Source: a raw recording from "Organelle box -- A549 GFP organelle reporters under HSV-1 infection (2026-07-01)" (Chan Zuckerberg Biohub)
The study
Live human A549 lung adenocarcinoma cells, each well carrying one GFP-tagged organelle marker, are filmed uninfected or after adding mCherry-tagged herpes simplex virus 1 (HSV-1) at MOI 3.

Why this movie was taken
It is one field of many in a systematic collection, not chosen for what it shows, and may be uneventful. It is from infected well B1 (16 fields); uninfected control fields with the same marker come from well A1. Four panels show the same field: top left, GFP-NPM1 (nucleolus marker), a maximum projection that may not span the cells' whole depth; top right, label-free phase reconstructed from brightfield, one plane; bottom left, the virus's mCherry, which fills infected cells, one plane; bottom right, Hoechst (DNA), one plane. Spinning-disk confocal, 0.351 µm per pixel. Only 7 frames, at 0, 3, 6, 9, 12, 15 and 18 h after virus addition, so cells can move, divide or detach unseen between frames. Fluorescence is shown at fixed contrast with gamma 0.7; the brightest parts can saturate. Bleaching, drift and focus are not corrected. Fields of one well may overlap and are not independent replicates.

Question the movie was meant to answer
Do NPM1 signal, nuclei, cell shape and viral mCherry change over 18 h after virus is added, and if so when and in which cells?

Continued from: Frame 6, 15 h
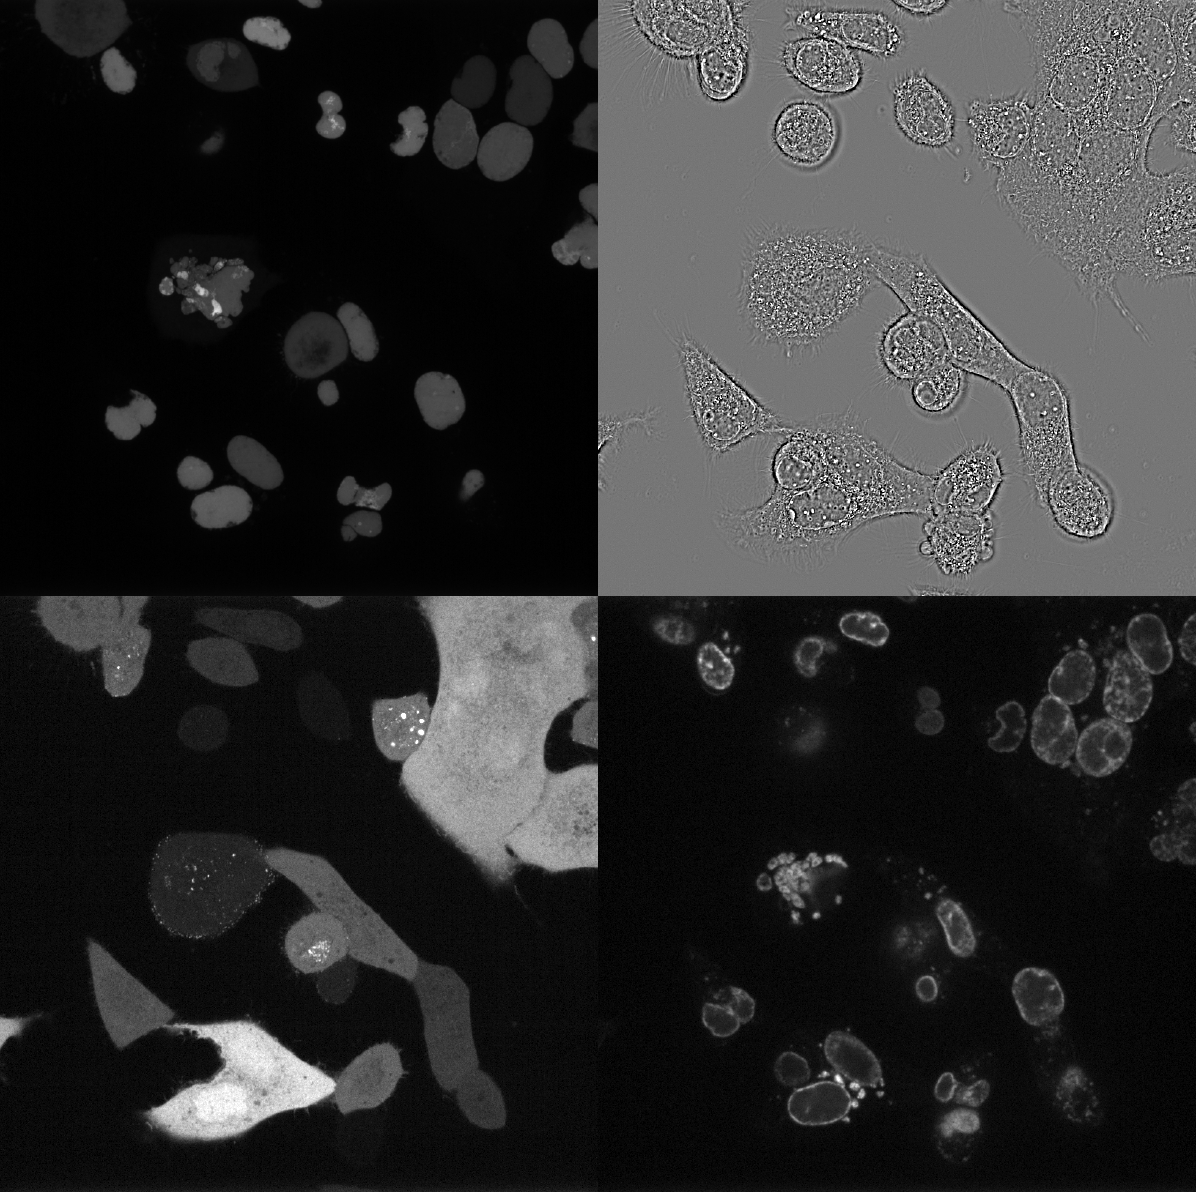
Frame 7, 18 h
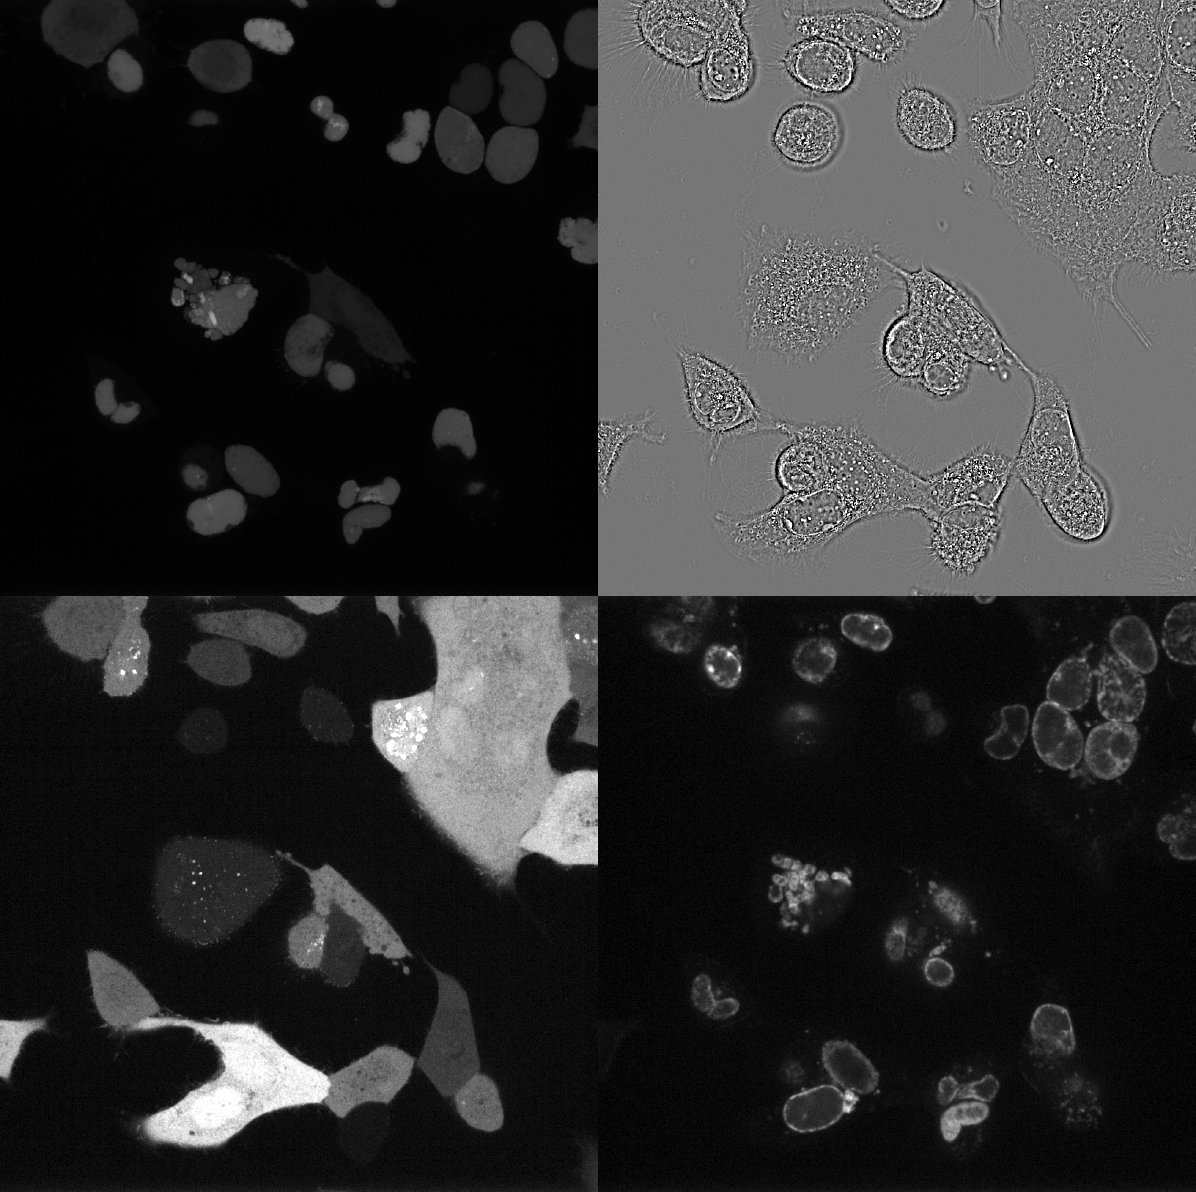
The elongated central cell appears to be degenerating. Its Hoechst-stained nucleus shrinks and blurs while NPM1 goes from nuclear to filling the cell body, which retracts to thin tethers and sheds small fragments. It keeps its mCherry, now dotted with dark vacuole-like gaps, so the nuclear barrier has probably failed before the plasma membrane.

In the cell near the top, NPM1 now fills the body evenly around a rounded, Hoechst-rimmed nucleus, favouring leakage over mitosis. A weak cytoplasmic haze also appears in the left spindle-shaped cell and in a nearly mCherry-negative rounded cell beside the lower body, so leakage need not follow reporter level.

The large sheet's mCherry has plateaued and its nuclei still confine NPM1. The right-edge cell is now brighter than the sheet across a sharp border, so they remain separate. The small neighbour's foci have multiplied. The micronucleated cell has lost its visible cytoplasmic NPM1, supporting re-import, while its mCherry stays faint.

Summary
HSV-1 delivers its genome to the nucleus, where viral transcription and replication compete with host nuclear organisation. At 0 h, these spread A549 cells concentrated NPM1 in compact nucleoli. By 3 h, many nucleoli had dimmed and broken into granules before mCherry was detectable; uninfected cells kept theirs throughout. mCherry was barely visible at 6 h, obvious at 9 h and widespread but unequal by 12–15 h. By 9 h, chromatin in most nuclei of strongly expressing, multinucleate bodies had moved toward the rim around dark spaces, probably replication compartments, and NPM1 had become nearly uniform or, in a few nuclei, stranded. Many weaker expressers had rounded or retracted by then, though some later respread; the two largest bright bodies stayed flat. One central cell entered an apparent mitosis at 9 h and held a cluster of small chromatin bodies by 12 h, clearly micronuclei by 15 h, without a visible division. NPM1 filled the bodies of a few cells at 15–18 h, including an early-expressing upper-left body that retracted and an elongated cell that shed fragments, so nuclear confinement was failing in a minority while the large sheet retained it.

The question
Yes for timing and, in part, for which cells. All four features change. Typical nucleolar-to-nucleoplasmic NPM1 contrast falls from about 4 at 0 h to 2.5 at 3 h, 1.7 at 6 h and 1.3 by 12–18 h, including in cells with little or no later mCherry. Cell rounding is clear at 6 h and broad at 9 h. mCherry emerges at 6 h and rises through 18 h, most strongly in the upper-right sheet, its right-edge and small neighbours and the lower body; the sheet nearly plateaus after 15 h. Chromatin rims are clearest in bright cells at 9–18 h. Two other fields of this well lose nucleolar contrast on the same schedule. In three uninfected fields nucleoli stay compact, cells stay spread apart from occasional mitotic rounding, and the sheet of cells grows denser. Imaging stress or bleaching alone therefore does not explain the changes, and HSV-1 is known to redistribute NPM1 (B23) with the help of its UL24 protein (PMC3019417), though nothing here identifies the viral factor. Early NPM1 loss and rounding do not scale with mCherry cell by cell: a dim cell may still be infected. There is one well per condition, and 3 h gaps hide some cell identities.

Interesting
1. The central cell's mitosis appears to end in slippage and micronuclei, with faint mCherry. Mitosis is reported to almost cease by 6 h at a similar dose in other cells (PMC6584977, citing earlier work), so a mitotic-looking cell at 9 h is notable. Uninfected fields show apparent divisions but also contain multilobed and micronucleated cells, so infection need not be the cause. Micronucleation is fairly certain, its cause unknown. Five-minute imaging of tubulin and lamin in both wells would test this.

2. The large sheet and the lower body hold several nuclei, stay flat and keep NPM1 nuclear, while some dimmer cells round or leak. The upper-left body breaks the pattern: as bright as the sheet at 9 h and apparently binucleate, it retracted and lost NPM1 confinement by 15 h. Fusion could pool viral products, or already large, multinucleate cells could express more, but neither guarantees survival of shape. The association is weak, from few cells. Membrane dyes in two differently labelled populations, with and without fusion-blocking anti-gD, would test the role of fusion.

3. In the elongated cell, NPM1 spreads through the body while mCherry is retained, suggesting that the nuclear barrier fails before the plasma membrane. HSV-1 is known to dilate nuclear pores and impair the envelope (PMC6584977). Reduced NPM1 import is an alternative. Confidence is moderate for redistribution, low for mechanism. An NLS reporter, lamin imaging and a membrane-impermeant dye would distinguish them.

